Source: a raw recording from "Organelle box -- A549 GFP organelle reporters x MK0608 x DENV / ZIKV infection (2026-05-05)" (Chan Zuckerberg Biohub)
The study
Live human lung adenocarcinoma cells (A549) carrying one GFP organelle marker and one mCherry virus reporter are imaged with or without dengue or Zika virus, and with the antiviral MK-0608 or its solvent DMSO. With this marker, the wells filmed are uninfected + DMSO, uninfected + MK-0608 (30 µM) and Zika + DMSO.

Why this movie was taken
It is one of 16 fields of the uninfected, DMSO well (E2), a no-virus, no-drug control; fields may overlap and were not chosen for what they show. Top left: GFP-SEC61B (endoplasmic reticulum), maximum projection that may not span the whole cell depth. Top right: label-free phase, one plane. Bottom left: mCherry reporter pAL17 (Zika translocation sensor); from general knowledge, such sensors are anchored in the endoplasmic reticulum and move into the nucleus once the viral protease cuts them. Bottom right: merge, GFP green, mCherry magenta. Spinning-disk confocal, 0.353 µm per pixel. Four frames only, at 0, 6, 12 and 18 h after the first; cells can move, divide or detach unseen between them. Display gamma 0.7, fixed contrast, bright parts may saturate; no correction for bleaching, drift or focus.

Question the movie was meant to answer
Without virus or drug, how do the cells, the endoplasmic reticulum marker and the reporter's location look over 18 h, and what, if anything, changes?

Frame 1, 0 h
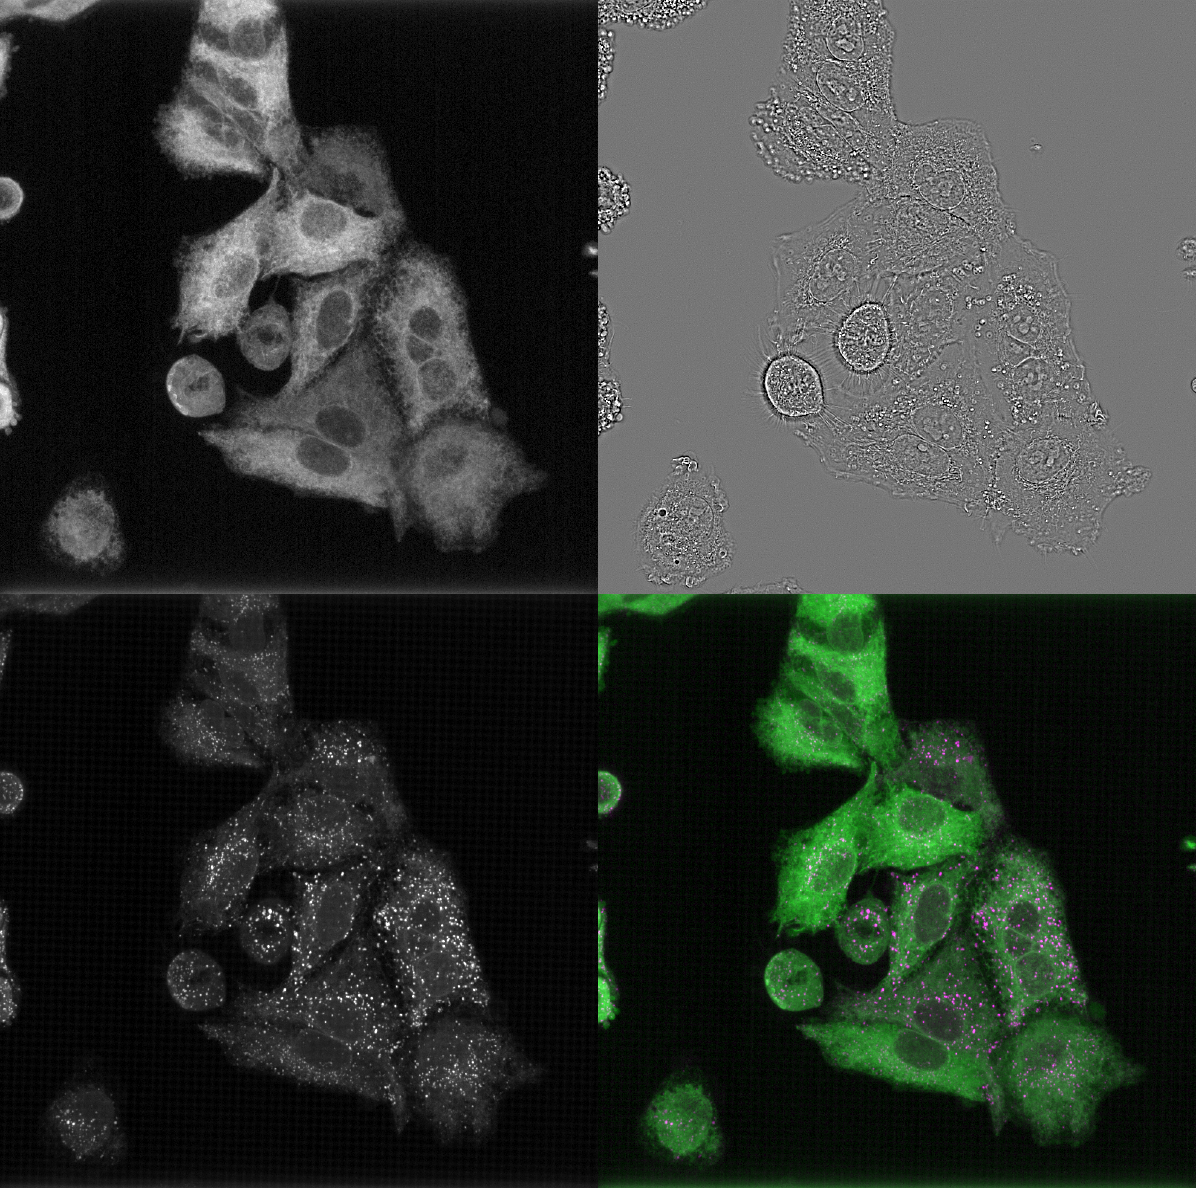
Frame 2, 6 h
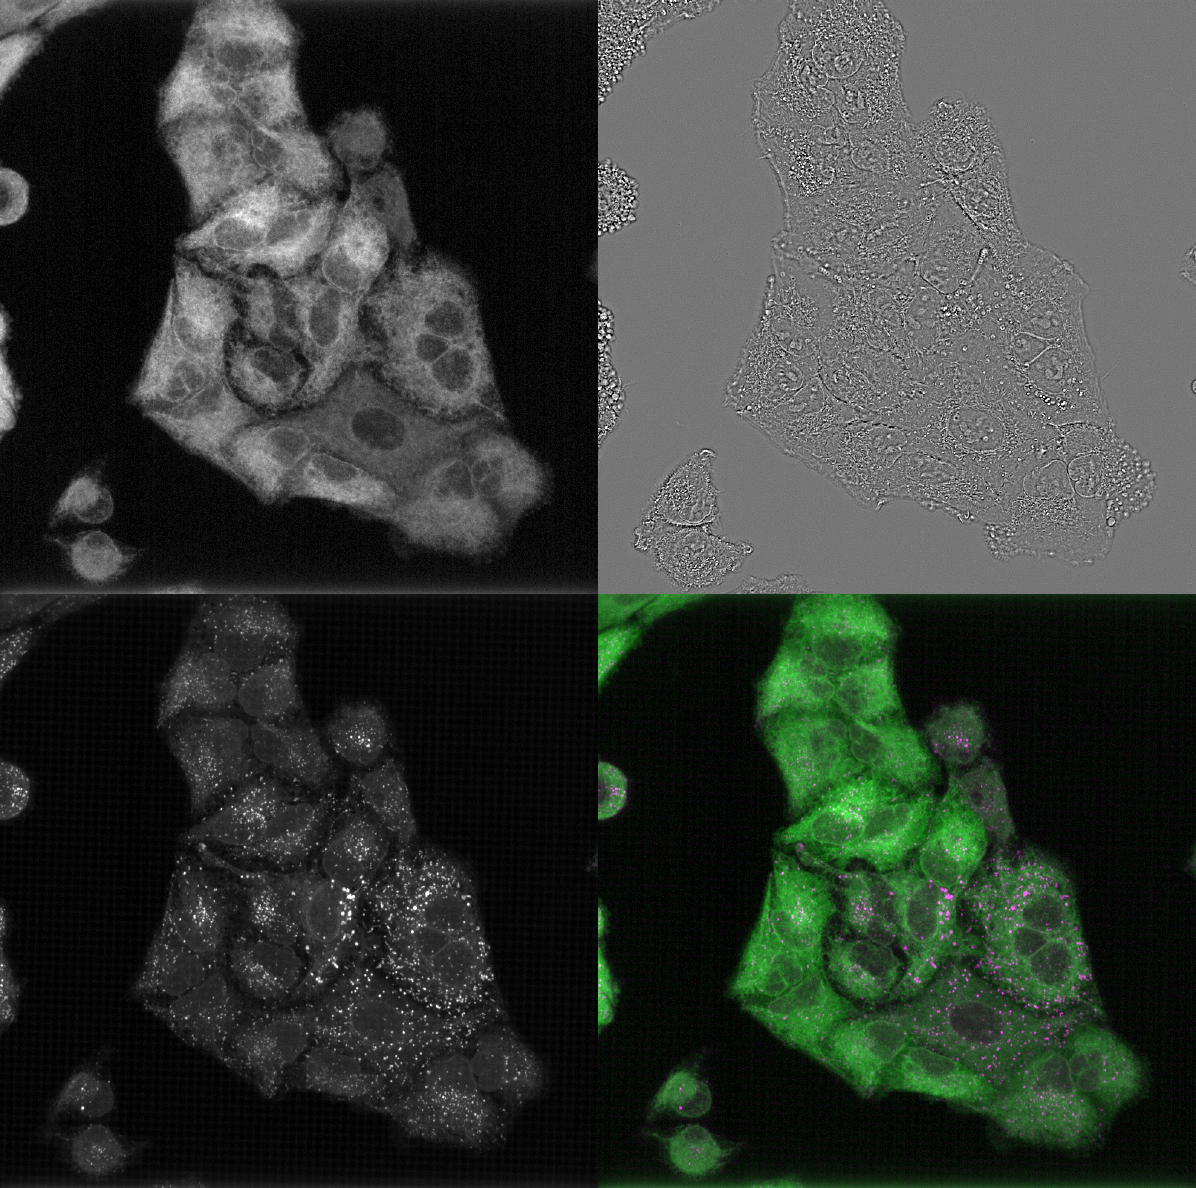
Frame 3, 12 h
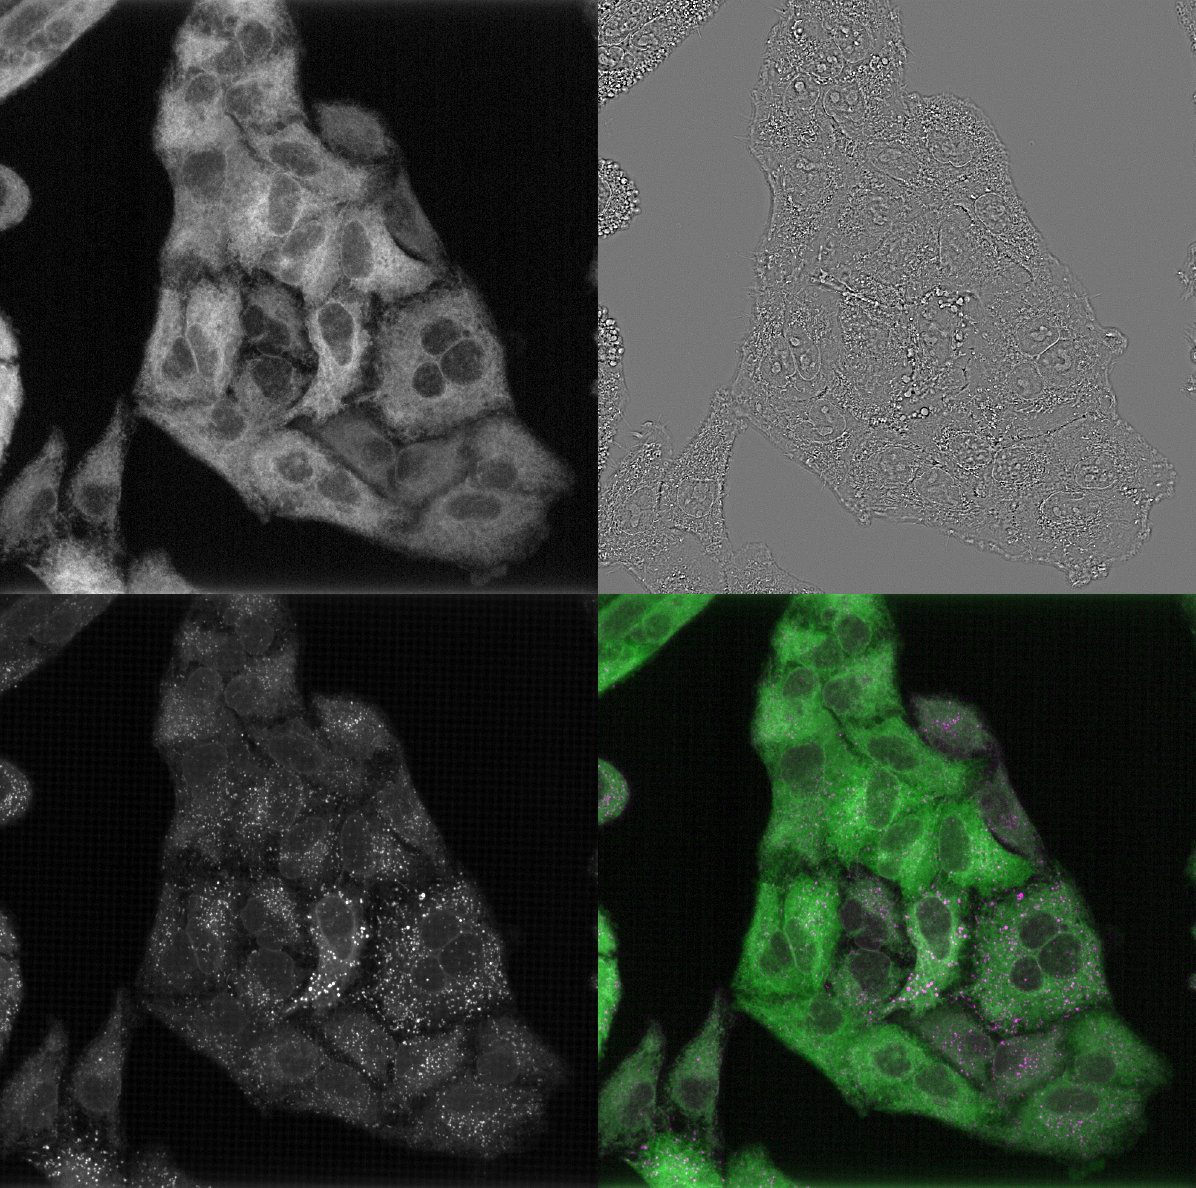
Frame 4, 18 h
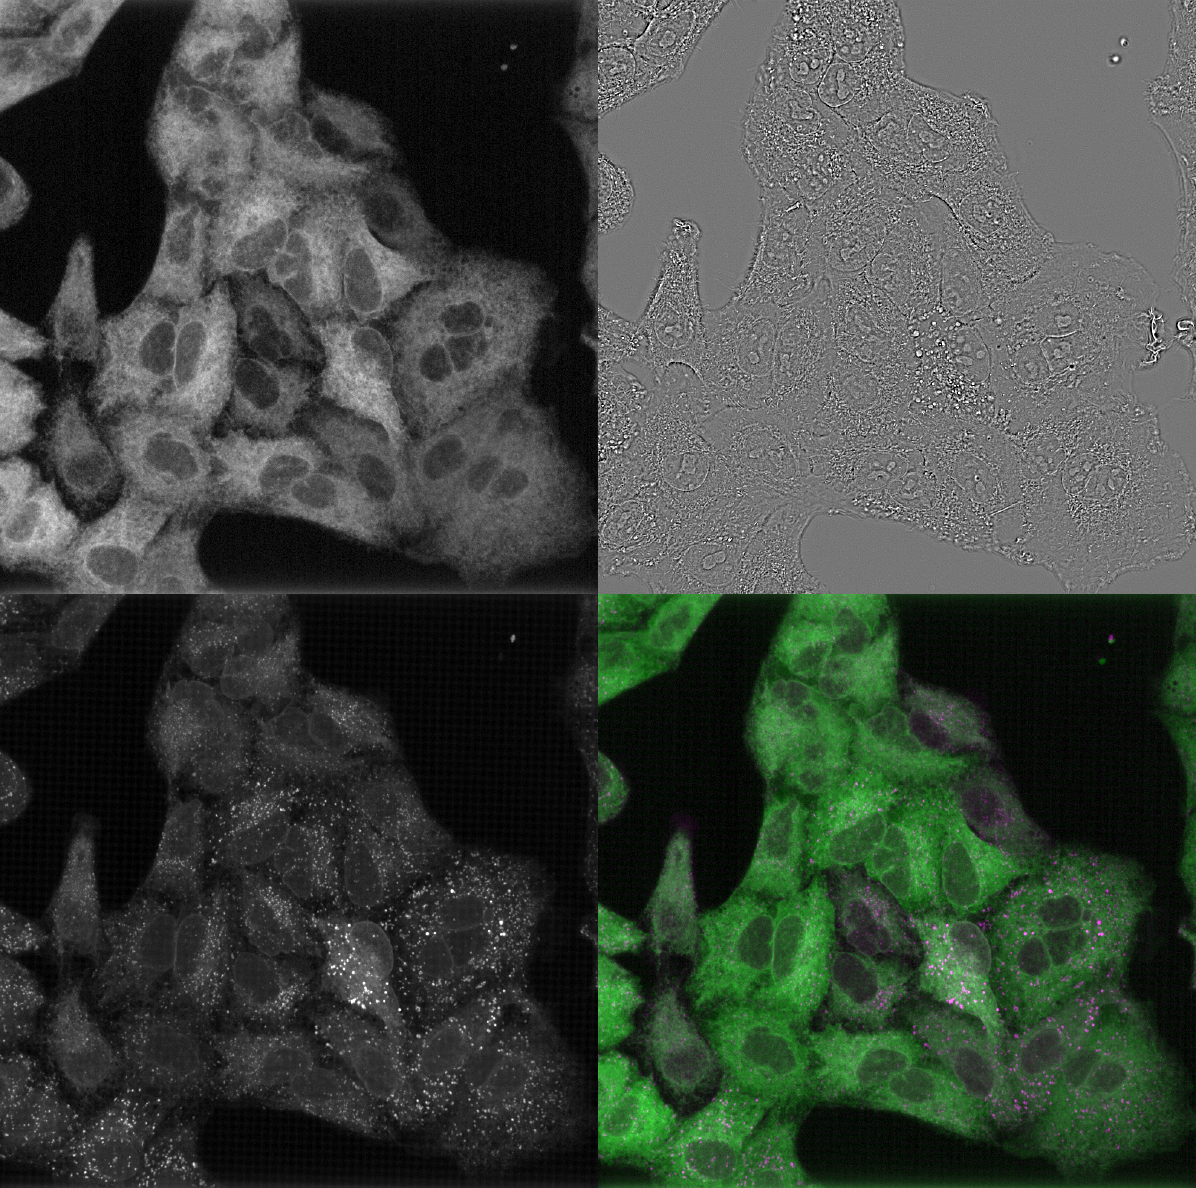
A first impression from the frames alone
An uninfected cell goes from clustered sensor puncta to brighter diffuse sensor to vesicle-filled cytoplasm. Seen: puncta enlarge and gather beside the nucleus (6 h). The cell then narrows and its diffuse sensor brightens (12 h). By 18 h it is broad again, with prominent phase vesicles and the nucleus pushed toward one end. Earlier notes measured about 2.2-fold more sensor but only about 1.4-fold more SEC61B, so thickness alone may not explain it. Inference: impaired lysosomal clearance of the sensor, macropinocytosis or vacuolation, ER stress from sensor load, or early senescence. No neighbour does this as strongly, so the cause is probably inside this cell. It matters because such a cell could be scored as a weak positive.

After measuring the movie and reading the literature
One uninfected cell brightens its virus sensor
In one uninfected lung cancer cell the spread-out signal of a Zika sensor doubled over 18 hours as its cytoplasm became denser and grainier, but the sensor did not collect in the nucleus as it does in infected cells, so ordinary variation between cells is the likeliest but untested cause.

What cannot be tested comes first: there are no sections, no lysosome, stress or viability marker, and only four frames. The cause is untested, and an automated attempt to rank this cell's change against others failed because it did not link the cell itself.

What is seen, in one tracked cell: diffuse sensor rises 2.2-fold and SEC61B 1.4-fold over 18 h while the field barely changes; their ratio goes from 0.29 to 0.43. The rise survives other filters and outline changes. The three-nucleus neighbour falls from 0.36 to 0.29. Granules increase from 34 to 57 per 1000 µm2 while falling elsewhere.

The first reader's sequence is only partly right. Summed puncta signal ends where it began, so nothing shows puncta becoming diffuse sensor, although saturation limits that measurement. The outline stays near 760 µm2 while the ER-bright area more than doubles. Granules make no ER holes, in a test that finds implanted 20% holes, and show no overlap with puncta, in a weaker test. They are not enriched at the edge at 12 h, which withdraws my earlier hint of surface bodies.

Thickness or projection could contribute. SEC61B is a maximum projection that may miss depth, and the sensor's projection is not stated. Yet the ratio rises at matched SEC61B level, and 5 of 6 rounded-cell discs show no raised ratio; one does, at 0.38. A sensor-specific gain is likely, not proven.

The state is uncommon, not unique. In four uninfected DMSO fields 1.0% of 7042 sampled points reach 0.43, but none in its own field outside the cell. One compact granular cell in field_E_2_2 has similar values by hand outline, though its granular patch averages lower. Of 119 granular patches in three fields, only this cell's has high sensor. These last facts count against calling it routine, so I lower ordinary compaction plus expression or turnover drift to 55%.

It does not look infected. Nucleus/cytoplasm falls from 1.00 to 0.61, whereas filled nuclei are plain in the Zika field. My nuclear finder misses many filled nuclei, so its 0 of 174 uninfected against 3 of 27 infected is weak support. Plain sensor intensity does flag uninfected objects, so nuclear localisation is the safer readout.

The record is silent and has no paper. The nearest opened paper, PMC9640912, reports no translocation in mock cells. What remains new is a one-cell anecdote.

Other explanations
1. Compaction, thickness or projection only, about 14%: explains the joint rise; the matched-SEC61B test is against it, the rounded-cell test mostly so (5 of 6 discs). The sensor panel's projection type is not stated, so it is not fully excluded.
2. Slower lysosomal clearance or ER turnover of the sensor, about 14%: the target keeps puncta signal per area (about 0.03) while the field's halves. Against: puncta do not accumulate (saturation limits this) and no granule-puncta match was found, in a test that detects only about half overlap. Untested with markers.
3. Early stress, blebbing or pre-extrusion, about 9%: rising granules and compaction. Against: intact nucleus and envelope, still attached at 18 h, no edge enrichment of granules. Later fate unseen.
4. Macropinocytic vacuolation, about 3%: small granules without SEC61B holes, but a projection could hide holes.
5. Senescence or ER stress from sensor load, about 3%: untested; no enlargement seen.
6. Overlying cell, wrong identity, focus or bleaching, about 2%: one nucleus, fixed neighbours, most granules inside its outline at 18 h, neighbours do not copy the change.

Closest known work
Nearest: PMC9640912 (passages opened), an ER-anchored dengue protease reporter in U2OS. Same: live imaging with mock controls; no nuclear translocation and no perinuclear ER rise in mock cells (n=12); infection scored as nuclear reporter/ER. Differs: cell line, virus; no single mock cell with rising cytoplasmic sensor in the passages read. What is left as new is only this one-cell description.
PMC12336820 (passages opened): same reporter family; notes non-specific proteolysis of mCherry on blots.
PMC3931630 (passages opened): mCherry resists acid quenching and can be released in lysosomes; a lead for the puncta.
PMC7744050 (passages opened): constitutive ER-phagy of excess membrane proteins in yeast; a lead.
PMC9267113 (passages opened): drug-induced vacuolation in A549; no drug here.
PMC5479053 (listing only, not opened): single-cell reporter fluctuation as a measurement problem.

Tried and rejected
- Puncta dissolving into diffuse sensor: total unchanged; saturation makes it a lower bound.
- Thickness as full explanation: see matched-SEC61B and rounded discs.
- Granules as ER-excluding vacuoles: none seen, with implanted holes as positive control. Granules as sensor-filled: only overlap near half excluded.
- Granules as edge blebs: no enrichment at 12 h.
- Automated tracking for rarity: 45 links in DMSO fields, target not linked, so the target cannot be ranked. Eight links in the MK-0608 field: 2 with ratio change 1.3x or more, none with sensor 1.4x or more.
- Sensor-filled object detector: 20 objects in the infected field at 18 h but also up to 13 in uninfected frames, so plain intensity does not separate infection.
- Nuclear finder: 0 of 174 nucleus measurements over 0.15 in five uninfected fields, but only 3 of 27 in the infected field, although many more filled nuclei are visible: it misses filled nuclei, so this supports the comparison only weakly.
- Per-field power law: slopes 0.3-1.0, wide scatter.

